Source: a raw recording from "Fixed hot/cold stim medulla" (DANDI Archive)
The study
The authors image live larval zebrafish by two-photon microscopy while the water flowing past them is warmed and cooled, to ask how medulla neurons represent hot and cold. Optical planes are recorded one after another, each during its own run of the same sequence of about 18 min.

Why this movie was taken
It is one plane (index 6) of fish 85, 6 days post fertilisation, nac -/-; Elavl3-H2B:GCaMP6s, one recording of many and not chosen for its content. The indicator is in neuronal nuclei; each small spot is a nucleus, brighter when its neuron is active. One grey panel, 171 frames, 0-1068 s, each a 6.3 s average of 15 raw frames, so faster events are blurred. Pixels 0.893 µm. Approximate temperature: 24.7 °C at start; 18.4 by 77 s; 25.2 by 103 s; 30.8 by 160 s; 28.7 by 194 s; 33.6 by 214 s; near 32.3 during 250-320 s; near 18 during 412-497 s; near 25.2 during 541-626 s; near 32.2 during 660-734 s; 25.3 by 807 s; near 17.9 during 920-971 s; 28.9 by 1005 s; 25.3 by 1051 s; 30.2 at end. Lightly smoothed, fixed contrast, gamma 0.75; no motion or bleaching correction. Fine speckle is photon noise; focus may drift. The field may include neighbouring regions and be rotated or mirrored; no structures are labelled.

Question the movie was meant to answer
Does the activity of neurons in this plane change with water temperature, and if so when and where?

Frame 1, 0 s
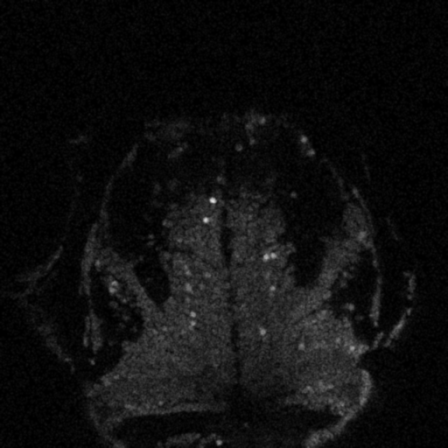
This is the brain of a living 6-day zebrafish larva, cut optically through a plane that should include the medulla. Densely packed neurons fill two halves separated by a dark midline cleft, with bands of nuclei extending to each side. The tissue is broad at one end and tapers toward the other; another medulla recording in the dataset tapers the same way into a narrow column, probably the approach to the spinal cord, so I take the narrow end as caudal and the broad end as rostral. The unlabelled gaps are probably fibre-rich neuropil, ventricle or tissue outside the brain, because the H2B tag confines GCaMP6s to neuronal nuclei. When a neuron fires, calcium enters and reaches the nucleus, so its spot brightens and then fades over seconds; the signal follows activity slowly and cannot resolve single spikes.

In other work on larval fish, sensory neurons of the trigeminal ganglion detect heating and cooling of the skin and send this information to the hindbrain, where neurons can encode temperature level or its rate of change and help drive swimming. The coming warming and cooling will test which neurons here follow heat, cold or change.

At about 24.7 °C most nuclei are uniformly dim, consistent with low firing. A scattered minority stand out, including bright caudal nuclei close to the midline and a neighbouring pair in the opposite half. These may be spontaneously active, or simply carry more indicator or resting calcium; one frame cannot separate these, so this is only a reference state.

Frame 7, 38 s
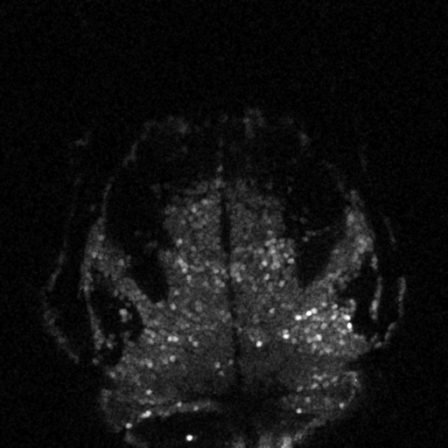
Neurons begin to respond at the very start of cooling, long before the water is cold, and they do so in two steps. First, neurons packed into a lateral cluster, in the same half as the bright pair at the start, raise their nuclear calcium at 25-31 s and hold it. The water is flat until about 28 s and has then fallen by less than half a degree, so a small drop, or the onset of falling temperature, is enough for them. A few medial neurons in matching positions were already brighter at 13-19 s, while temperature was steady, so these at least were spontaneously active. Then, by 38 s and about 23.4 °C, the lateral cluster brightens further while many neurons join across both halves, including a group around the earlier pair and scattered cells in the opposite lateral region, which responds more weakly.

The lateral neurons are probably recruited by cooling, perhaps through trigeminal input, with the later spread reflecting wider sensory processing, arousal or a swim. One cooling ramp cannot separate these. The asymmetry could be real or come from a tilted plane. The bright caudal nuclei near the midline have faded, so they may have been spontaneously active. Focus drift may add to changes in single nuclei, but it poorly explains such clustered, widespread brightening.

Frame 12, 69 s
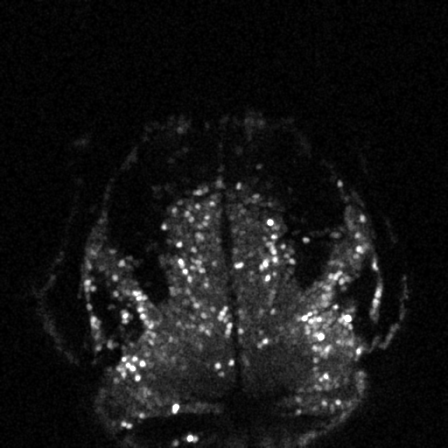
As the water keeps cooling toward 19 °C, the cold response becomes stronger and reaches more neurons, and they build up over tens of seconds. Part of the diffuse medial signal of 38 s is gone by 44 s, mostly in the half of the first lateral cluster, so that part was probably a brief arousal- or swim-related event, though a small focus shift could contribute. The first lateral cluster keeps rising. A row of neurons in the same half's medial tissue climbs from 44 s, with a counterpart across the midline. A compact rostrolateral cluster in the opposite half also rises from 44 s, its band of nuclei follows from about 50 s, and a small group beside the midline strengthens from 57 to 69 s.

The response is now clearly bilateral, so the earlier asymmetry was partly one of timing. Staggered recruitment fits neurons with different cold thresholds or slow integration of cold input, but slow nuclear calcium, continuing drift and elapsed time could also contribute. Rewarming should test whether these neurons follow cold.

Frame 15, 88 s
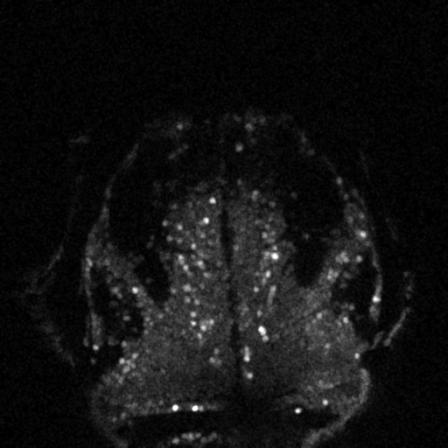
The cold-driven network peaks as the water reaches its minimum, then quietens quickly once rewarming begins. At 75 s, near 18.4 °C, neurons throughout the medial tissue and both lateral regions brighten together. By 82 s many are fading, and by 88 s both lateral clusters and the band beside them have lost most of their signal. This ties them more firmly to cooling, since elapsed time alone would not predict a fall at the turning point.

At 88 s the water is probably near 21 °C, still cooler than at the start, so many of these neurons may follow falling temperature or adapt, rather than report absolute cold. The peak may also include arousal or a swim.

A few neurons beside the midline do the opposite: faint at 75 s, they strengthen through 88 s, while a nearby pair stays bright. They may respond to warming or to release from cold, but a focus shift could have brought them into view; the next heating should help decide.

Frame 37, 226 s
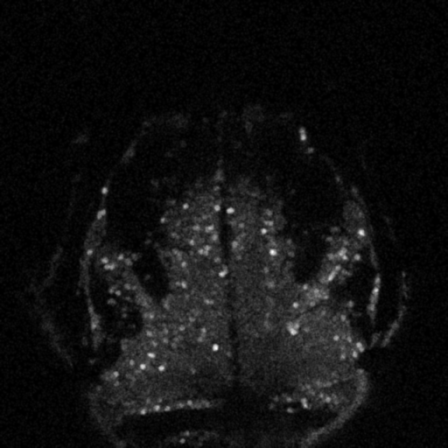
Rewarming quiets the cold-active network, and heat then recruits a different one. Compact groups in the two lateral bands and a few medial pairs fire from 94 s, peak near 101-107 s as the water reaches 25 °C, and fade by 132 s while it slips back toward 24 °C. They return with the next warming, from about 144-151 s, and are off again by 182 s as the water cools, so rising temperature fits them better than warmth itself. At 163 s, as warming ends near 31 °C, a transverse row of medial neurons on both sides and many other medial cells flash on with them, and most are gone by 170 s.

A second broad heat response begins at 207 s, peaks at 214 s near 33.6 °C and is already fading at 226 s, while the water is still about 34 °C. Adaptation or dependence on heating rate therefore fits better than a response to cooling, though strong heat, arousal or a swim may add breadth. One neuron beside the midline was also active at 157 s, supporting repeatable heat tuning.

A rostrolateral cluster that was active at 88 s brightens at 176-182 s, with the water still near 30 °C, but is dim by 188 s although cooling continues; falling temperature alone does not explain it. Caudal neurons near the midline are active at 113-126 s and again near 182 s. The tissue moves by up to about 4 µm with each warming, so changing focus may reveal or hide such single cells. The midline neurons I thought might respond to warming are silent from 113 s, so release from cold, or focus drift, now fits better.

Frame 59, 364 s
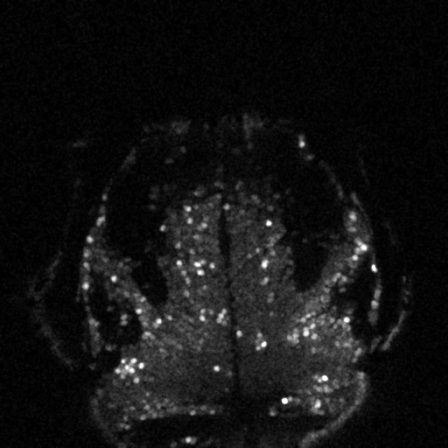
Sustained heat now isolates a small set of neurons that stay active while the water is held warm. By 251 s the broad response of 214-226 s has faded, although the water stays near 32.3 °C, so most of those neurons were transient: adapting, driven by the change itself, or tied to arousal or a swim. In contrast, a compact cluster near the inner end of each lateral band, faintly active in one half at 226 s, is strong from about 239 s and stays so to 320 s. This persistence across small focus shifts is the best evidence so far for neurons that report heat level, although they were silent at 163-170 s near 31 °C, so they probably need hotter water or integrate heat slowly.

Cooling then switches populations. The heat clusters hold until about 346 s, near 28 °C, while medial neurons start to join; by 364 s, at about 25.5 °C, they have lost roughly two thirds of their signal. Rostrolateral groups, strongest in one half, and lateral and medial neurons on both sides now fire. Since the water is still mild, falling temperature, or a threshold near 25-27 °C, probably drives them rather than deep cold; the coming cold hold should test this.

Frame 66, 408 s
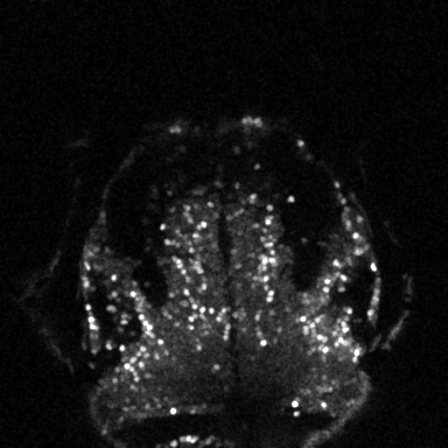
As the water falls from about 25 °C toward 18 °C, cooling recruits neurons progressively rather than all at once. Paired medial columns, sparse at 364 s, fill in until 408 s, as do both lateral regions and bands. Cells along the outer rim on each side brighten steadily too; they appear to lie outside the brain and could be cranial sensory neurons. A short row beside the midline appears late, strengthening from 396 to 408 s. This resembles the staggered build-up in the first cooling, so elapsed time alone is a poor explanation; different cold thresholds or slow integration of cold input remain likely. The two halves now respond much more evenly.

Some early responders decline meanwhile. The compact rostrolateral cluster peaks around 383 s, near 22.5 °C, and then weakens slightly and becomes less concentrated, while a neuron beside the midline fades by 390 s. They may adapt, or prefer mild or fast cooling. The plane's slow displacement also turns around at 383-390 s and could exchange individual nuclei, but the continued medial rise afterwards is probably neural. The cold hold will show which responses need ongoing cooling.

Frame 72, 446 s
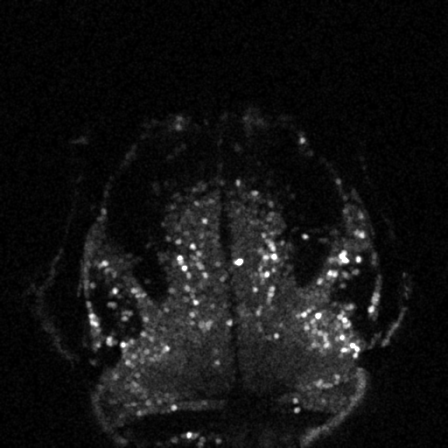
Holding the water near 18 °C separates the cold-recruited neurons into those that adapt and those that keep firing. The paired medial columns thin gradually from about 421 s, and the short row beside the midline has mostly faded by 440 s, with one nucleus still bright. These neurons probably need ongoing cooling, or adapt over tens of seconds, although their slow decline partly reflects slow nuclear calcium. In contrast, one half's lateral cluster stays densely active through 446 s, making it the best candidate so far for reporting sustained cold. Its counterpart weakens, so the evenness I noted at 408 s was temporary.

New activity also builds during the hold. A spot beside the midline, possibly two touching nuclei, appears faintly at 415 s and is strong by 427-446 s, while neurons in the lateral band on the same side brighten. They may integrate cold slowly. Continuing focus drift could exchange individual nuclei and exaggerate the asymmetry, but it poorly explains such different time courses in neighbouring groups.

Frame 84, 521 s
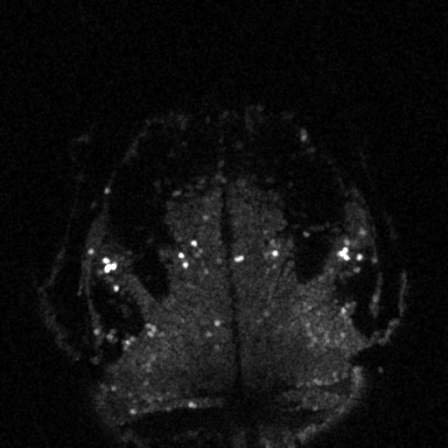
The cold hold shows that some neurons report cold for as long as it lasts. The dense lateral cluster, my best candidate for this, stays active through 496 s, although its signal sags by roughly a third. It weakens by 509 s and is almost silent at 521 s, when the water is near 22 °C. That timing fits sustained cold input being withdrawn, or active suppression by warming, better than adaptation. A reduced set of medial neurons and the spot beside the midline also last through the hold, so my earlier suggestion that the columns need ongoing cooling fits only some of their cells. Many neurons brighten together at 459 and again at 490 s with the water steady, which fits brief arousal or swimming. The cells between the lateral cluster and its band that join around 484-496 s may therefore reflect such events as well as slow integration of cold.

Compact groups in both lateral bands, already moderately active late in the hold, strengthen with rewarming: one by 515-521 s, the other after 509 s and still rising at 521 s. This echoes the paired response at 101-113 s. Focus drift may affect single nuclei, but it poorly explains groups rising and falling in opposite directions.

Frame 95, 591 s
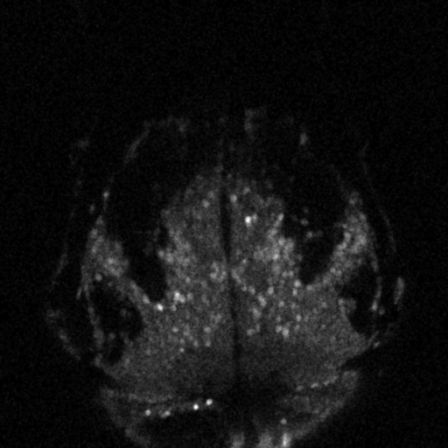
The network falls nearly silent once the water settles near 25.2 °C, then fires broadly without any listed temperature change. The compact groups in both lateral bands stay strong at 534 s, fade together through 547-553 s and are almost off by 565 s, along with several medial neurons. Ending as warming stops suggests a response to rising temperature rather than to 25 °C itself. The spot beside the midline is gone by 528 s, as expected if its drive came from cold.

A caudal neuron near the midline and its weaker neighbours do the reverse, building from 547 s and remaining active through 591 s. They did the same at 113-126 s, also after a warming to 25 °C. They may be released by the end of warming, but the plane returns to a similar focus both times, so drift could also reveal them.

At 591 s medial neurons and both lateral bands brighten abruptly, probably with arousal or a spontaneous swim, while the dense cold cluster barely changes. A focus shift may contribute, but poorly explains so many nuclei. Broad events such as those at 38 and 459 s therefore need not encode temperature directly; the 75 s peak differs, since it recurs in other recordings of the same sequence.

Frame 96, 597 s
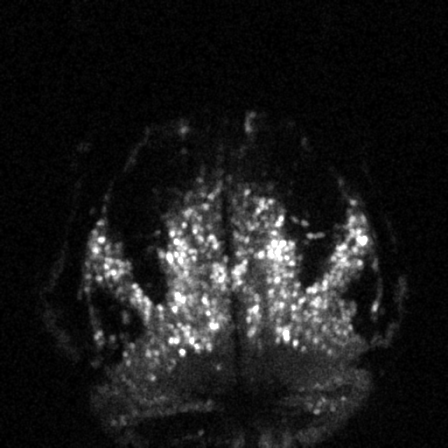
Neurons across much of this plane fire together at a steady temperature of about 25.2 °C, turning the modest rise at 591 s into a plane-wide event within about 6 s. Both medial columns and both lateral bands brighten most, along with nuclei beside the midline, including many cells previously recruited by cold or heat. The event is not universal: the rostrolateral cluster that answered cooling so strongly and the dense cold cluster join only partly, and the outer-rim cells hardly at all. The most likely cause is a vigorous spontaneous swim or struggle with arousal, since no temperature change is listed here; neither behaviour nor other unlisted stimuli are recorded.

The tissue also shifts: a rostral row of bright nuclei disappears, different ones appear nearby, and the persistently active caudal neuron is no longer distinct among its bright neighbours, so its loss may not mean silence. Refocusing alone poorly explains such symmetric brightening, or why some cold-responsive groups are spared. Shared activation here means that broad recruitment alone cannot establish temperature tuning; sustained, repeatable responses remain stronger evidence.

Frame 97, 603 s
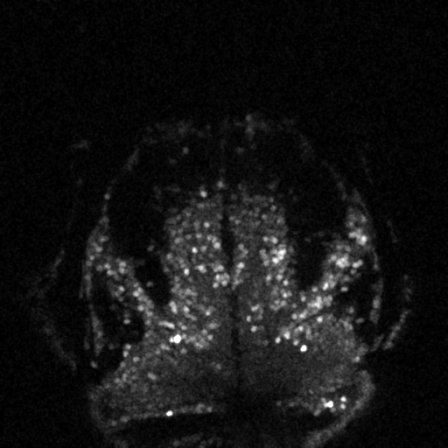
The plane-wide burst is already subsiding, which shows it was a brief event rather than a new sustained state. Within about 6 s, neurons in both medial columns and both lateral bands lose most of their added signal, with no listed temperature change. They are not silent: one lateral band, the medial group on the same side, cells beside the midline and the clusters at the inner ends of the bands stay moderately active, probably as nuclear calcium clears after firing stops or as some cells fire on.

The fall resembles that of the cold cluster between 82 and 88 s, so the end of firing is enough to explain it. Focus still matters, because the tissue is displaced more now than at the peak, by about 2 µm, rather than back in place. That displacement would fit a vigorous swim or struggle, but behaviour is not recorded, so this remains a guess. The caudal neuron that was active before the burst is not distinct, and bright nuclei appear in the rostral band; either change could be focus or activity.

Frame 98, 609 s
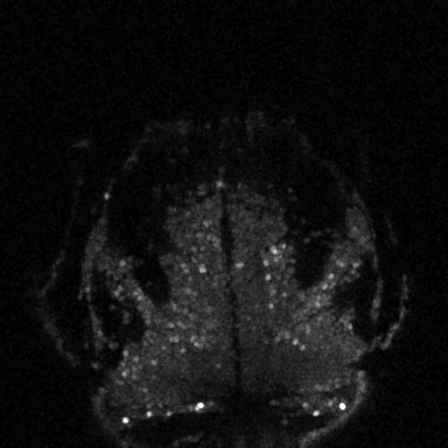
The plane-wide event is now nearly over, returning most neurons to low signal within about 12 s of the 597 s peak while the water stays near 25.2 °C. Both medial columns and lateral bands dim together. A smaller set remains active: a compact medial group on the side that was stronger at 603 s, scattered nuclei along both lateral bands and a few beside the midline. These neurons may still be firing, or their nuclear calcium may be clearing more slowly. The shared decline fits the end of a brief arousal or swim episode, though behaviour is not recorded.

The tissue is still displaced from its position before the burst: the rostral edge differs in shape, and a row of bright rostral nuclei appears, probably brought into focus. The two brightest nuclei at the bases of the lateral bands are lost or much dimmer, so neither they nor the rostral row can be read simply as activity changes. The caudal neuron that had stayed active before the burst is now no brighter than its surroundings; it may have stopped firing or still be out of focus.

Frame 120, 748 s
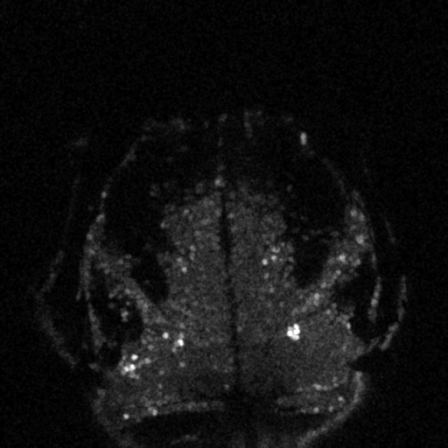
The second long heating again recruits a transient response first and a sustained one later. The caudal neuron near the midline is only faintly visible again at 616-622 s. A small, brief brightening at 628 s coincides with the start of warming, and most neurons are quiet by 635 s. The paired groups in the lateral bands then rise from 641 s and peak at 647 s, near 30 °C, when the transverse medial row and other medial cells flash with them, repeating the pattern of 163 s. By 653 s the row has faded and scattered lateral and rostral cells are bright; by 678 s activity is weak and diffuse. This is expected if many neurons respond to rising temperature or arousal.

A compact cluster near the inner end of one lateral band rises gradually from about 685 s, is strong by 704 s and reaches its plateau near 729 s, roughly 70 s after the water reached 32 °C; mirror-image neurons strengthen more weakly. This repeats the 239-320 s pattern and strengthens the case for heat-level coding. The plane is nearly still meanwhile, so the slow onset points to slow integration rather than focus.

A rostrolateral group in the weaker half is modestly active from 697 s and brightens at 748 s, just after cooling begins, at less than half its rise during cooling. If it is the earlier group, falling temperature alone cannot explain its activity.

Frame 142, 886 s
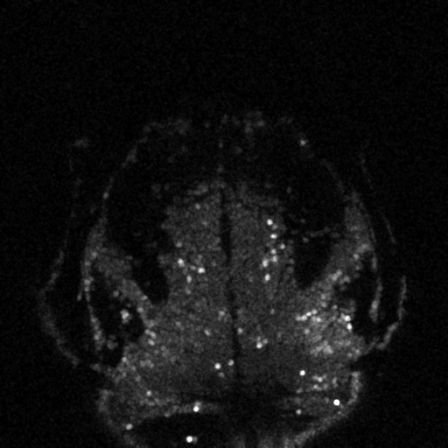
Cooling again switches the brain from heat-active to cold-active neurons, this time in two episodes. The compact heat cluster and its mirror-image neurons remain strong at 773 s, fall through half their signal near 785 s, at about 27 °C, and are nearly gone by 798 s, as expected if they report warmth. The rostrolateral group flickers but stays modestly active until about 810 s and quietens as the ramp ends near 25 °C. It therefore still follows falling temperature in part, despite its activity in steady heat.

Paired medial neurons and a small group beside the midline rise at 773-817 s as the water reaches 25.3 °C, then quieten by 842-861 s while temperature only drifts to 24.2 °C. Renewed cooling begins at about 867 s, and by 886 s, near 22 °C, many nuclei in matching positions fire again. These neurons therefore seem to follow falling temperature rather than mild cool itself.

One lateral cluster, only modest at 792-817 s, starts with a few nuclei at 861 s, near 24.3 °C, and becomes dense by 886 s. It also began to respond near 24.5 °C in the first cooling, which fits a threshold around 24-25 °C better than a distinctly colder one. Isolated bright rostral nuclei may partly reflect focus shifts.

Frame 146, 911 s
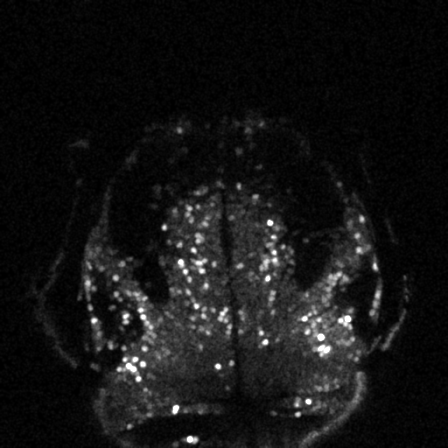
The third cooling recruits the cold network stepwise again, which makes progressive recruitment a repeatable property rather than an effect of elapsed time. The water has been falling since about 867 s and is near 19 °C at 911 s. A few cells in each medial column are already active at 886 s; more join with each step, and by 911 s the column opposite the dense lateral cluster is fuller than its partner. Neurons beside the midline strengthen by 898 s and more join by 911 s. Different cold thresholds or slow integration would explain this order.

The dense lateral cluster keeps strengthening and now contains several very bright cells. In the opposite half, the inner lateral band and a compact rostrolateral group strengthen sharply between 892 and 898 s and stay active, so the response becomes bilateral. A slight focus shift may sharpen that onset, and probably exchanges isolated rostral nuclei. One of a rostral pair near the midline stays steady while its partner dims by 911 s, so brightening is not uniform. The coming hold should separate sustained from adapting cells.

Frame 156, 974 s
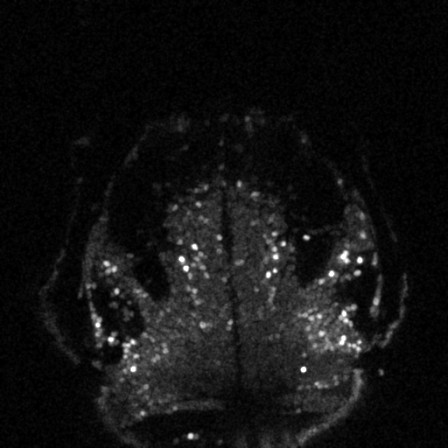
The second cold hold again separates adapting neurons from those that keep reporting cold. Recruitment finishes as the water reaches about 18 °C: both medial columns go on gaining active cells and peak together near 924 s, with the same column still the fuller one, so that imbalance is more than a difference in timing. Both columns then thin, along with neurons beside the midline and the compact rostrolateral group, as expected if they need falling temperature or adapt. A few nuclei in each column outlast the hold.

The dense lateral cluster stays active through 974 s with only a modest decline, repeating its behaviour in the earlier hold and strengthening the case for sustained cold coding. Several neurons in both lateral bands build from about 942 s, again suggesting slow integration of cold.

The loss of a rostral midline neuron and of isolated rostral nuclei between 930 and 955 s may partly reflect focus drift. Two isolated nuclei, bright only at 974 s, could mark early rewarming or drift; one frame cannot decide.

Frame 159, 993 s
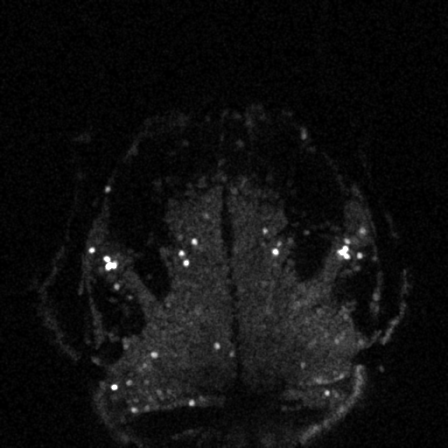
Rewarming shuts down the cold network within about 20 s and leaves a small, paired set of neurons firing. The dense lateral cluster is still strong at 980 s, keeps only a few bright nuclei at 986 s and is almost silent at 993 s, when the water is near 25 °C. The opposite lateral region and most medial cells fade with it. This repeats the loss at 509-521 s, so sustained cold drive is reliably withdrawn, or suppressed, by warming.

Compact groups in both lateral bands strengthen meanwhile. Both were already active late in the cold hold, and both rise from 986 s as their neighbours dim. This supports a paired response to rising temperature, with cold and warming cells intermingled or some cells driven by both. Several medial nuclei stay bright in the positions that were active during the rewarmings at 101-113 and 521-547 s, so these too probably follow warming rather than cold.

The two isolated nuclei of 974 s fade, which argues against a sustained warming response. Several rostral nuclei appear, through warming or slight focus drift.

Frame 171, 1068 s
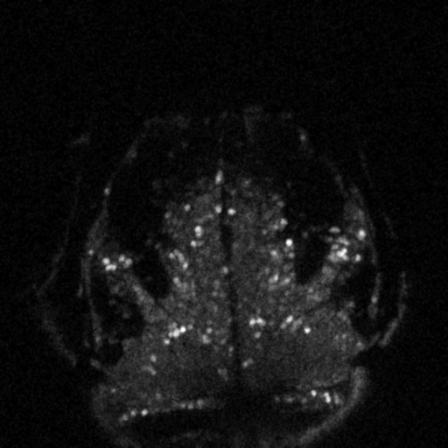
Two short warmings in quick succession recruit matching sets of neurons, repeating the heating responses of 163 and 647 s. The paired lateral-band groups are still firing at 1005 s, near 28.9 °C, and from 999 s a transverse row of medial neurons joins on both sides, strongest at 1005-1011 s. These fade through 1018 s and are nearly silent by 1024 s, although the water stays near 29 °C until about 1021 s, so they adapt or follow rising temperature rather than warmth. A few caudal neurons remain. At 1037-1043 s, as the water cools past 26 °C, cells along the outer rim and the edge of the lateral region fire on both sides, then quieten by 1055 s as cooling stops, consistent with a falling-temperature response; the rostrolateral cluster stays quiet. At 1068 s, near 30.2 °C, the band groups and medial row return abruptly in similar positions, with many more medial cells. Rising temperature probably drives them, though arousal or a swim may add to the breadth.

The plane looks displaced at 1030-1055 s and closer to its 1005 s position at 1068 s, so temperature-linked focus shifts may exaggerate this switching. Even so, the outer lateral rise and fall occurs between similar planes, which favours real activity.

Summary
Neurons in this plane appear to form intermingled, mostly bilateral populations that follow temperature change or level; nuclear GCaMP6s reports their activity slowly. Input from trigeminal thermosensory neurons is likely from other work but was not seen here. From the dim state at 0 s, cooling recruited lateral clusters and paired medial columns stepwise (25-75, 346-408 and 861-924 s). During cold holds many medial cells faded, while one dense lateral cluster stayed active until rewarming silenced it (509-521 and 986-993 s).

Heating recruited other cells. Paired lateral-band groups fired in each rewarming or heating (94-113, 144-163, 207-220, 515-553, 641-660, 986-1018 and 1068 s), and also built up late in the cold holds. A transverse medial row joined them briefly as the water passed about 29-31 °C (163, 647, 1005-1011 and 1068 s). Compact clusters at the inner ends of the bands arose later and persisted through heat (239-346 s; 704-773 s, mainly on one side). Near a steady 25.2 °C most neurons fell quiet, until a brief plane-wide burst at 591-609 s, probably arousal or a swim. The tissue moved by several micrometres, following heating and cooling with a lag of about 13 s, so focus shifts were partly locked to the stimulus.

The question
Yes: activity changes with temperature, and the movie answers this clearly for groups of neurons but only partly for single cells. Cooling repeatedly activates medial columns and lateral clusters; rising temperature activates lateral-band groups and a medial row, which quieten within seconds to tens of seconds once warming stops (1011-1024 s). Sustained cold responses appear in one lateral cluster (412-496, 924-974 s), and sustained heat responses near the inner ends of the bands. These last two outlive the tissue's movement, which favours real activity. Separating level from rate is less certain elsewhere, because adaptation and slow calcium overlap. The 597 s burst shows that broad activation can occur without any listed temperature change. Since motion follows the stimulus, repetition alone does not exclude focus effects, and the unlabelled anatomy prevents secure single-cell tuning or assignment to the medulla.

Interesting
1. Sustained cold activity is strongest in one lateral cluster in both holds, although much of the cold response is bilateral. This could be lateralised coding or a tilted plane; I have low confidence in true asymmetry. Volumetric imaging of several fish, registered to an atlas, would decide.

2. Cells along the outer rim on both sides, apparently outside the brain, brighten severalfold in every deep cooling (75, 408, 917 s) but hardly join the 597 s burst. They may be cranial sensory neurons supplying cold input, or another cell type; confidence is low. A ganglion marker, or ablation of these cells, would test this.

3. Cold- and heat-recruited cells take part in the burst at 597 s, so thermosensory and state- or movement-related signals may converge on the same neurons, while the rostrolateral cold cluster mostly stays out. A burst at the same time appears in one of three other planes of this fish that were compared, and in neither of two other fish, so it is not a fixed response to the sequence, though an unlisted disturbance is possible. I am fairly sure it includes neural activity, but unsure of its cause, because the tissue also moved. Tail recording, paralysed fish with fictive swimming, and a calcium-independent reference fluorophore would separate swimming, arousal and refocusing.

